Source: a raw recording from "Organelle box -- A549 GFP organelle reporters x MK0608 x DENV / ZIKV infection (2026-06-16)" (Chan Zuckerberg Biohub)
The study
Live human A549 lung adenocarcinoma cells carry one GFP organelle marker and one mCherry virus reporter. Wells are uninfected or infected, with DMSO or MK-0608, an inhibitor of viral genome replication. The collection allows these conditions to be compared; this movie is one of 16 fields from well C6, and fields may overlap.

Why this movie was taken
It is the Zika-infected, DMSO (vehicle) condition. Top left: GFP-G3BP1, a stress granule marker (maximum projection, possibly not the whole cell depth). Top right: label-free phase, one plane. Bottom left: mCherry pAL17, a ZIKV translocation sensor; from general knowledge, such sensors are anchored in the endoplasmic reticulum and move into the nucleus once cut by viral protease. Bottom right: merge, GFP green, mCherry magenta. Spinning-disk confocal; 4 frames at 0, 6, 12 and 18 h after the first frame. Filming began a few hours after virus was added; exact delay and dose are not given. 0.353 µm per pixel. Contrast is fixed, gamma 0.7; bright parts can saturate. Bleaching, drift and focus are uncorrected. Cells can move, divide or detach unseen between frames.

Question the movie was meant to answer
Do the distributions of G3BP1 and the virus sensor, and the cells' appearance, change over 18 h in this well, and if so when and in which cells?

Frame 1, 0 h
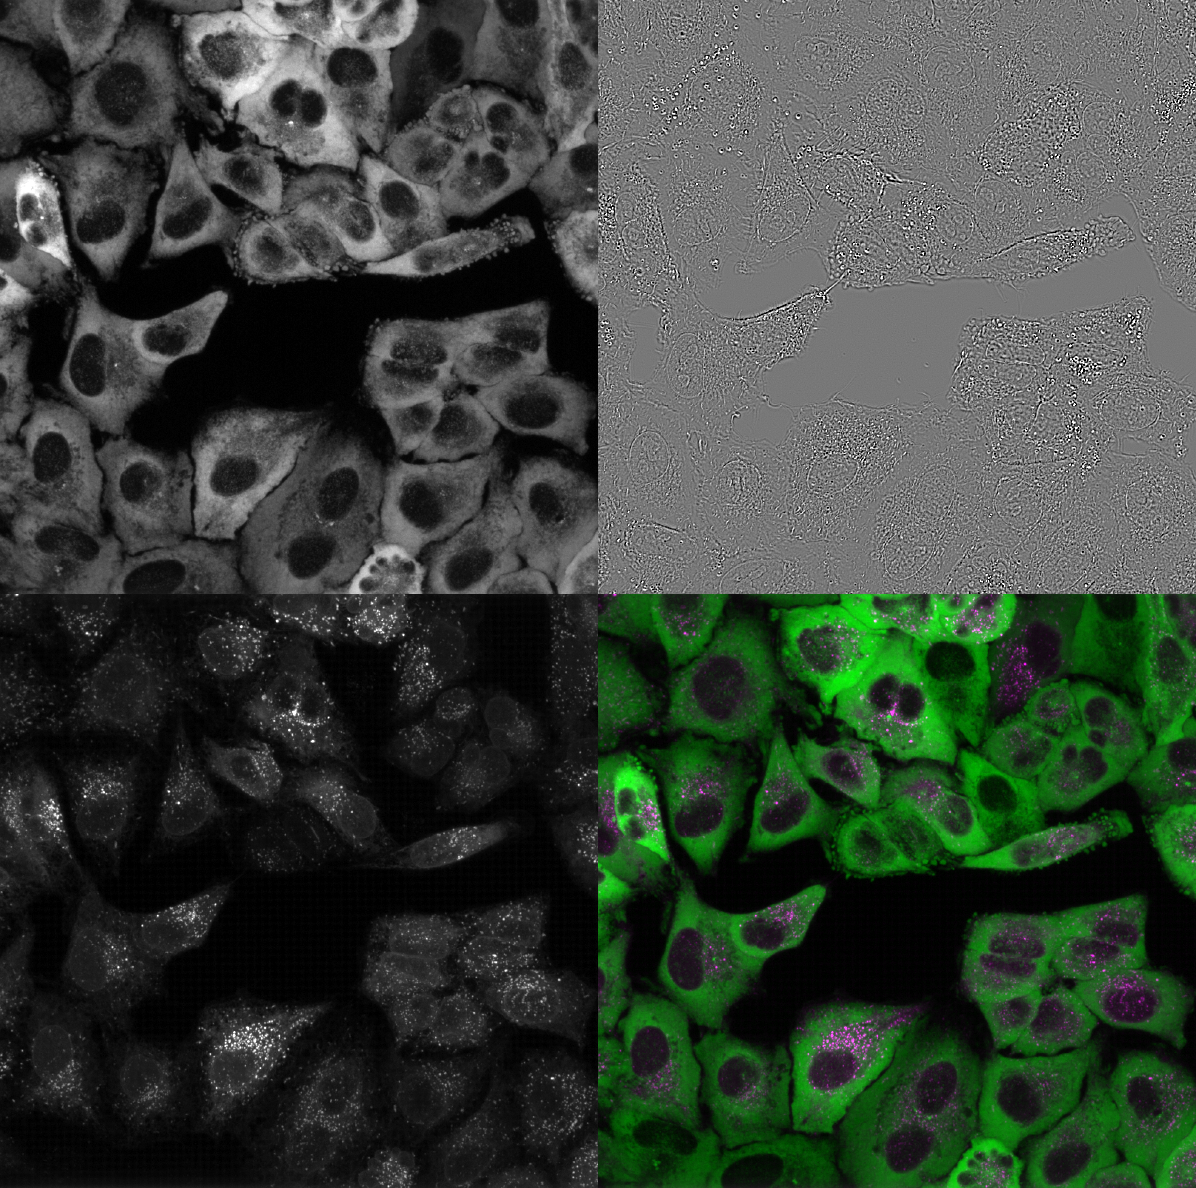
These A549 cells are being watched for two outcomes of Zika infection: whether they mount a stress-granule response, and whether viral protease becomes active. G3BP1 is an RNA-binding protein that normally stays dispersed in the cytoplasm. When translation initiation stalls, it condenses with untranslated mRNA into granules. In other work, flaviviruses often suppress that assembly, so infection need not produce granules. The pAL17 sensor should stay on ER membranes until the viral NS2B-NS3 protease cuts it, freeing mCherry to enter the nucleus. With only DMSO present, genome replication is not pharmacologically blocked.

At this point most cells look unstressed by this measure. G3BP1 fills the cytoplasm smoothly and leaves nuclei dark, with only rare bright specks, and its varying level between neighbours probably reflects unequal reporter expression. The sensor is mainly cytoplasmic, as faint haze and perinuclear puncta. The puncta may be mCherry accumulating in lysosomes, since it survives acid, rather than intact ER sensor. Most nuclei are dim. One cell at the right of the lower cluster has more signal over its nucleus, but puncta above or below it could explain this. Cells are spread and attached around a gap, though some have knobbly, blebbed margins and several have paired or lobed nuclei. Infection cannot yet be assigned to individual cells.

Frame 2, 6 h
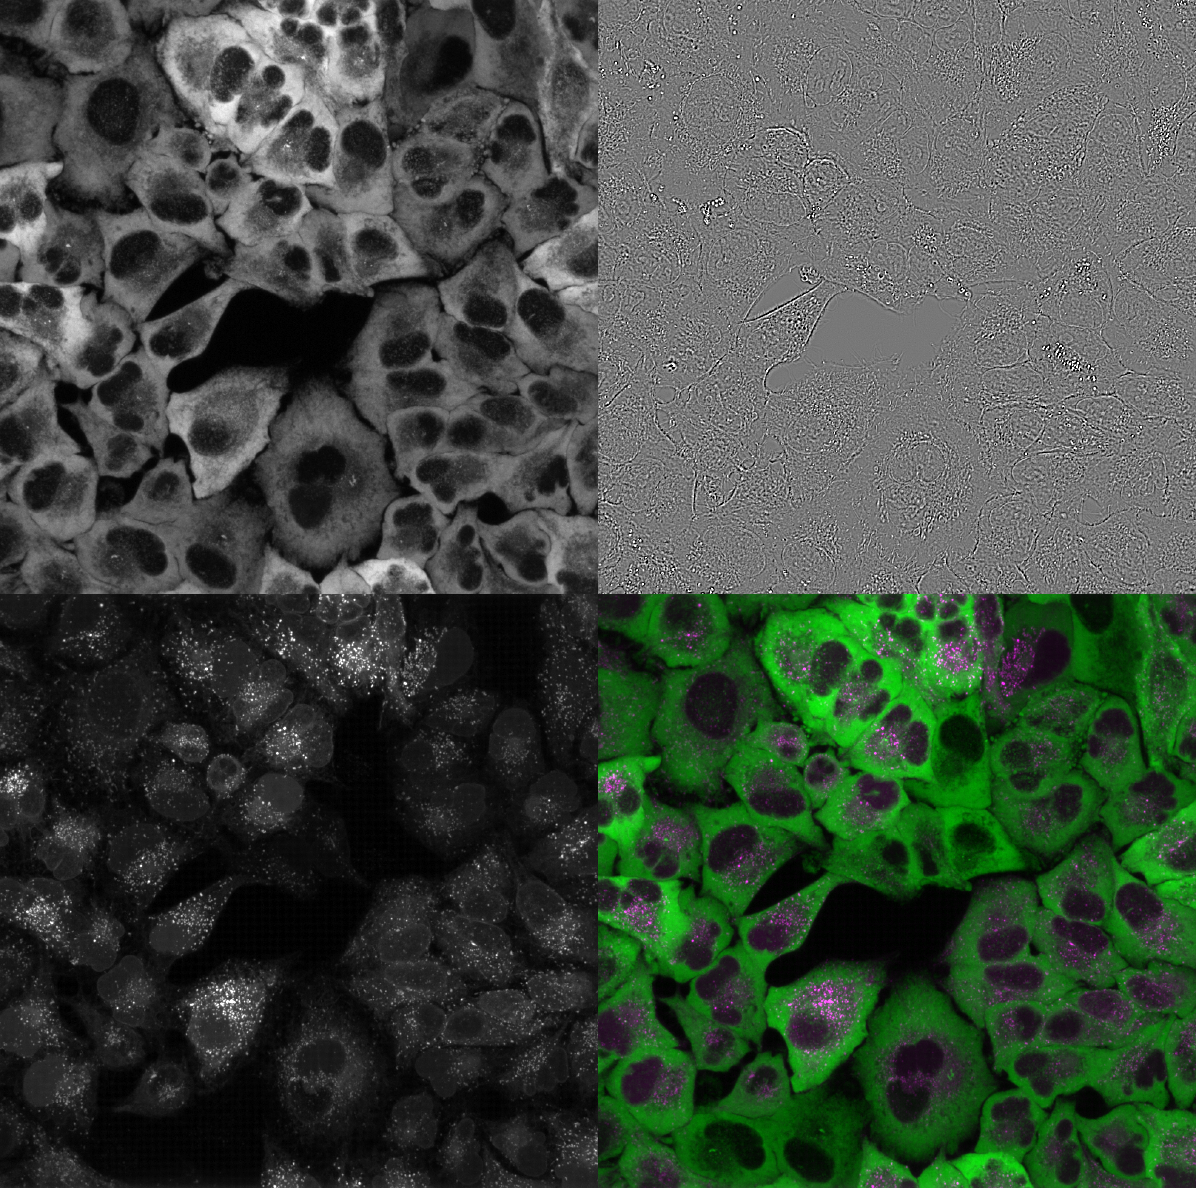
Viral protease has probably become active in a subset of cells. Several nuclei above the gap and near the field's edges now hold a smooth, sharply bounded mCherry fill, as expected if NS2B-NS3 has cut pAL17. About 17% of scorable nuclei now clearly exceed their surrounding cytoplasm, up from 3 to 4% at 0 h and against 6 to 9% in uninfected wells at the same time. The excess is modest and one other field of this well shows none, so background leakage may explain part of it. The fill is still weak, many other nuclei stay dim, and puncta persist, so cleavage looks early, partial and unsynchronised.

Kidney-shaped and lobed nuclei are common, some with sensor puncta clustered in the indentation. In other work, Zika builds a large replication compartment beside the nucleus (PMC13517270), which could dent it. Yet uninfected cells of this line are lobed just as often, and lobing has not measurably increased since 0 h. Nuclear shape therefore mostly reflects the cell line, perhaps through faulty division, and cannot mark infected cells here.

G3BP1 remains diffuse with only rare specks, as in uninfected cells, so no widespread stress-granule response accompanies the early sensor signal. The cells are still healthy enough to spread or migrate: cell-free ground has shrunk from about 15% to 4% of the field, and most of the blebbed margins beside the gap have smoothed. Division may also have added cells, as uninfected sheets fill their gaps too.

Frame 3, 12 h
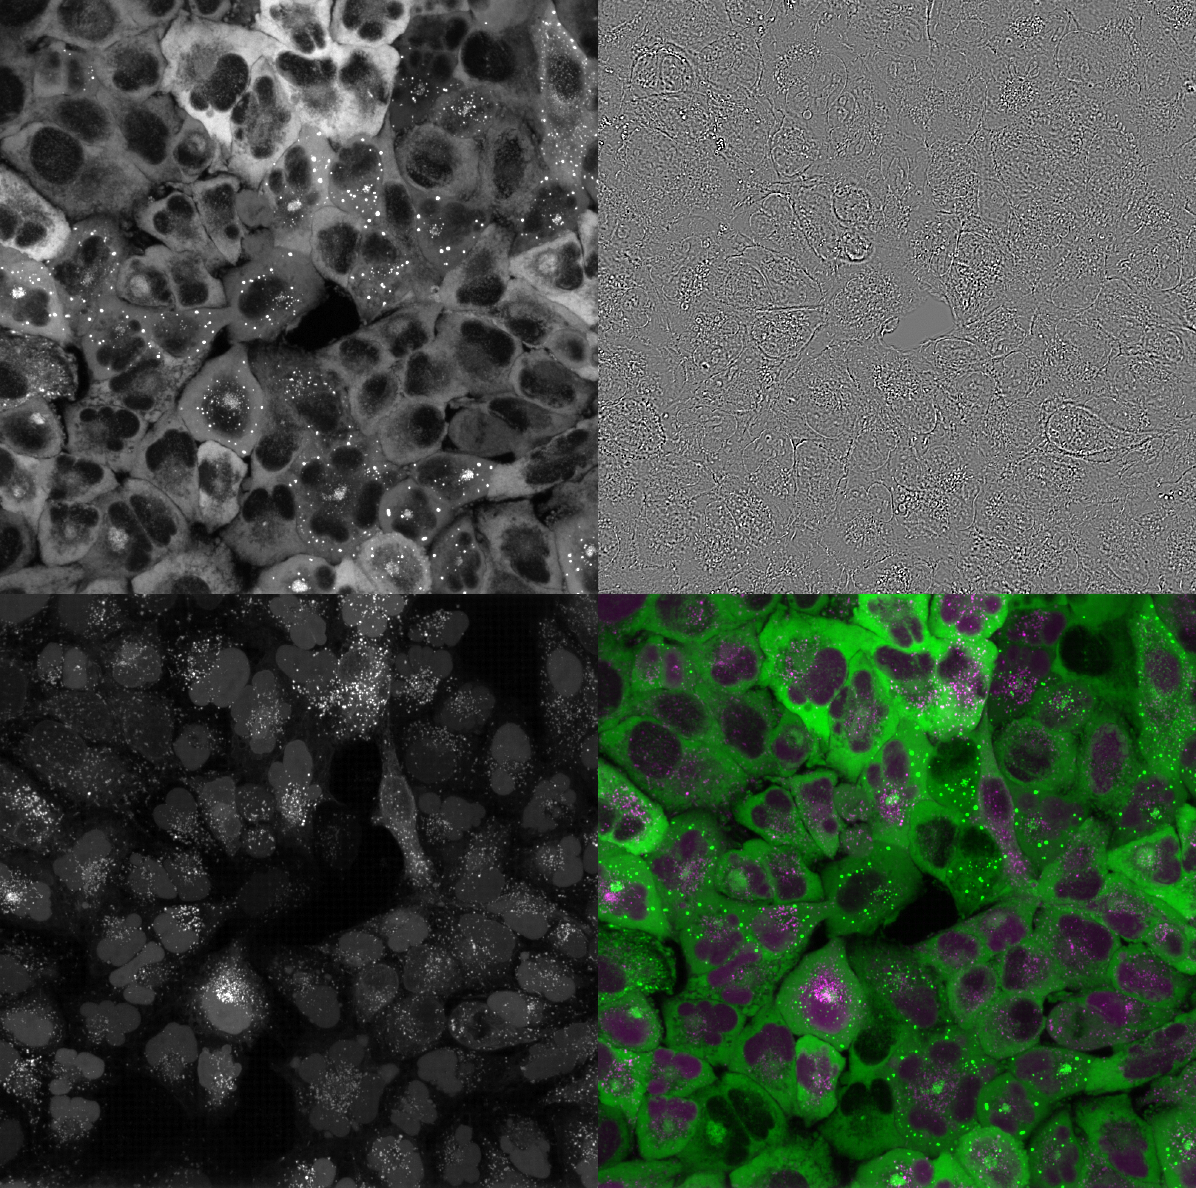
A subset of cells has now mounted a G3BP1 condensation response, after sensor cutting began across the population. At 6 h G3BP1 was almost uniformly diffuse. Now about a third of cells, above and beside the gap and scattered through the sheet, carry many round granules. Some also have a compact G3BP1 patch beside the nucleus. Uninfected cells stay near 1 to 3%, so infection rather than culture or imaging probably drives the response. The drug-treated infected well also stays near 3%, which suggests that granules need vigorous genome replication.

The trigger is not shown. Viral double-stranded RNA may have activated PKR: in other work on Zika-infected A549 cells, PKR phosphorylates eIF2α only after about 12 h, although bulk translation was not arrested (PMC10653888). That would favour stress granules. Small round RNase L-dependent bodies, which A549 cells form in response to double-stranded RNA (PMC7008361), also contain G3BP1 and would look the same here. Some juxtanuclear patches are tight granule clusters; others are smooth and sit in a nuclear indentation. The smooth ones may mark G3BP1 at viral replication zones, where it colocalises with viral double-stranded RNA in other work (PMC6613768), but no viral RNA marker tests this.

pAL17 mCherry now smoothly fills more than half of scorable nuclei, against under a tenth in uninfected wells, strengthening the case for spreading protease activity. Yet roughly two thirds of these cells keep diffuse G3BP1, perhaps through viral suppression or timing. Several granule-bearing cells near the gap have almost no sensor signal, so their infection cannot be scored. The sheet remains attached and has nearly closed the gap.

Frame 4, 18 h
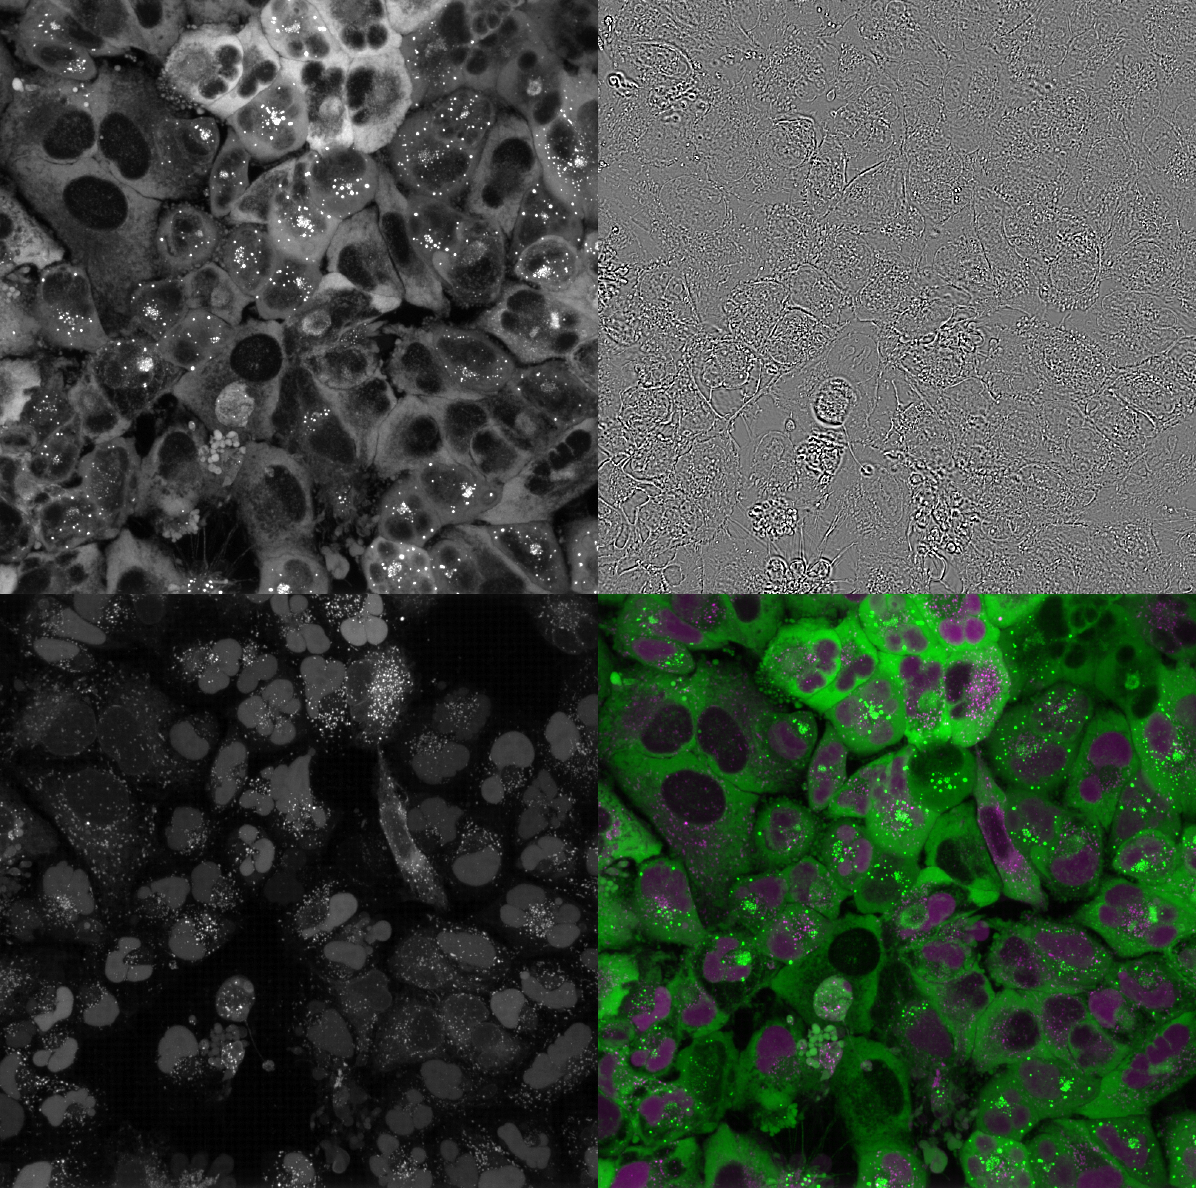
Infection has probably reached its damaging phase: sensor-filled nuclei are brighter, G3BP1 condensation has spread, and some cells are dying. Near the former gap, one cell has rounded up and another has broken into G3BP1-filled blebs, both carrying mCherry. That fits apoptosis after sustained viral stress, although isolated blebbed cells also occur in uninfected wells and death is uneven across this well. Toward the lower edge, other rounded, blebbed bodies and thin retraction fibres mark cells losing attachment, so the sheet is opening there even though the original gap has closed.

Nuclear mCherry is stronger in many lobed or fragmented-looking nuclei, as expected if cleaved pAL17 keeps accumulating, but the share of filled nuclei has not clearly risen since 12 h. A few large, spread cells offer a contrast, with smooth oval nuclei and diffuse G3BP1. Those in the group away from the gap still hold sensor in the cytoplasm and little in the nucleus, so they may be uninfected or at an earlier stage. The one beside the dying pair has almost no sensor anywhere and cannot be scored.

G3BP1 condensates now occur in about half of cells, up from a third, including most cells with filled nuclei. Tight clusters beside the nucleus are more numerous than at 12 h. Smooth or ring-shaped G3BP1 patches also remain in several nuclear indentations. In other cell types Zika's replication compartment is a ring-shaped body beside the nucleus (PMC13517270), so the replication-zone idea stays open for these patches. Granules may be moving inward and coalescing, but six-hour gaps cannot distinguish persistence from new waves.

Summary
Zika protease activity and the host stress response can be followed here together: NS2B-NS3 cutting of pAL17 should send mCherry into nuclei, while stalled translation can gather G3BP1 into granules. At 0 h, G3BP1 was mostly diffuse, the sensor mainly cytoplasmic and punctate, and most nuclei dim. By 6 h, weak, smooth nuclear mCherry in about a sixth of scorable nuclei suggested early cleavage, while G3BP1 stayed diffuse and cells were closing the gap. By 12 h, more than half of nuclei had filled and about a third of cells carried G3BP1 granules. These could be PKR-driven stress granules or RNase L-dependent bodies; G3BP1 alone cannot tell them apart. By 18 h, filled nuclei were brighter, about half of cells held granules, often clustered beside nuclei, and a few cells had rounded, blebbed or begun detaching, consistent with apoptosis. Protease signal therefore appeared before widespread condensation at the population level, and both were uneven between cells.

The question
Largely answered for the population. Nuclear sensor signal appears weakly in some cells at 6 h, is widespread at 12 h and is brighter, though not clearly in more nuclei, at 18 h. G3BP1 is diffuse at 0 and 6 h, then granular in a subset at 12 h and in more cells at 18 h. Obvious rounding and blebbing appear at 18 h. Lobed nuclei are present throughout and are as common in uninfected cells. Some sensor-positive cells keep diffuse G3BP1, and some large, spread cells change little. Two uninfected fields show neither change over 18 h, with under a tenth of nuclei scored as filled at 12 and 18 h and 0 to 3% of cells granular, so both responses depend on infection. In one infected field given MK-0608, nuclear sensor rises later and in fewer cells (about a fifth of nuclei at 12 h, over a third at 18 h), and only a few cells form granules. That fits a dependence on viral genome replication, though these are few fields and one well per condition. Six-hour gaps also prevent confident tracking of individual cells, so the order within one cell is unresolved.

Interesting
1. Some cells near the former gap contain G3BP1 granules at 12 and 18 h but almost no sensor. They may be infected cells lacking sensor expression, or uninfected neighbours under stress. The low sensor signal is clear, the cause unknown. Staining for viral RNA, NS3 and phosphorylated eIF2α would separate these.

2. Tight granule clusters already exist at 12 h and become more numerous at 18 h in this field, but two other fields of the well show little or no such shift. Cells may transport and fuse granules inward, or form new ones there. Confidence is low to moderate for the shift, low for movement. Imaging every few minutes, with microtubule disruption and viral RNA labelling, would test it.

3. Smooth or ring-shaped G3BP1 patches sit in nuclear indentations at 12 and 18 h, apart from the bright granules, and were not noticed in the uninfected fields. In other work Zika's replication compartment is a ring-shaped body beside the nucleus (PMC13517270) and G3BP1 colocalises with viral double-stranded RNA (PMC6613768), so these may be replication zones. Confidence is low to moderate. Co-staining for viral double-stranded RNA and NS3 would test it.

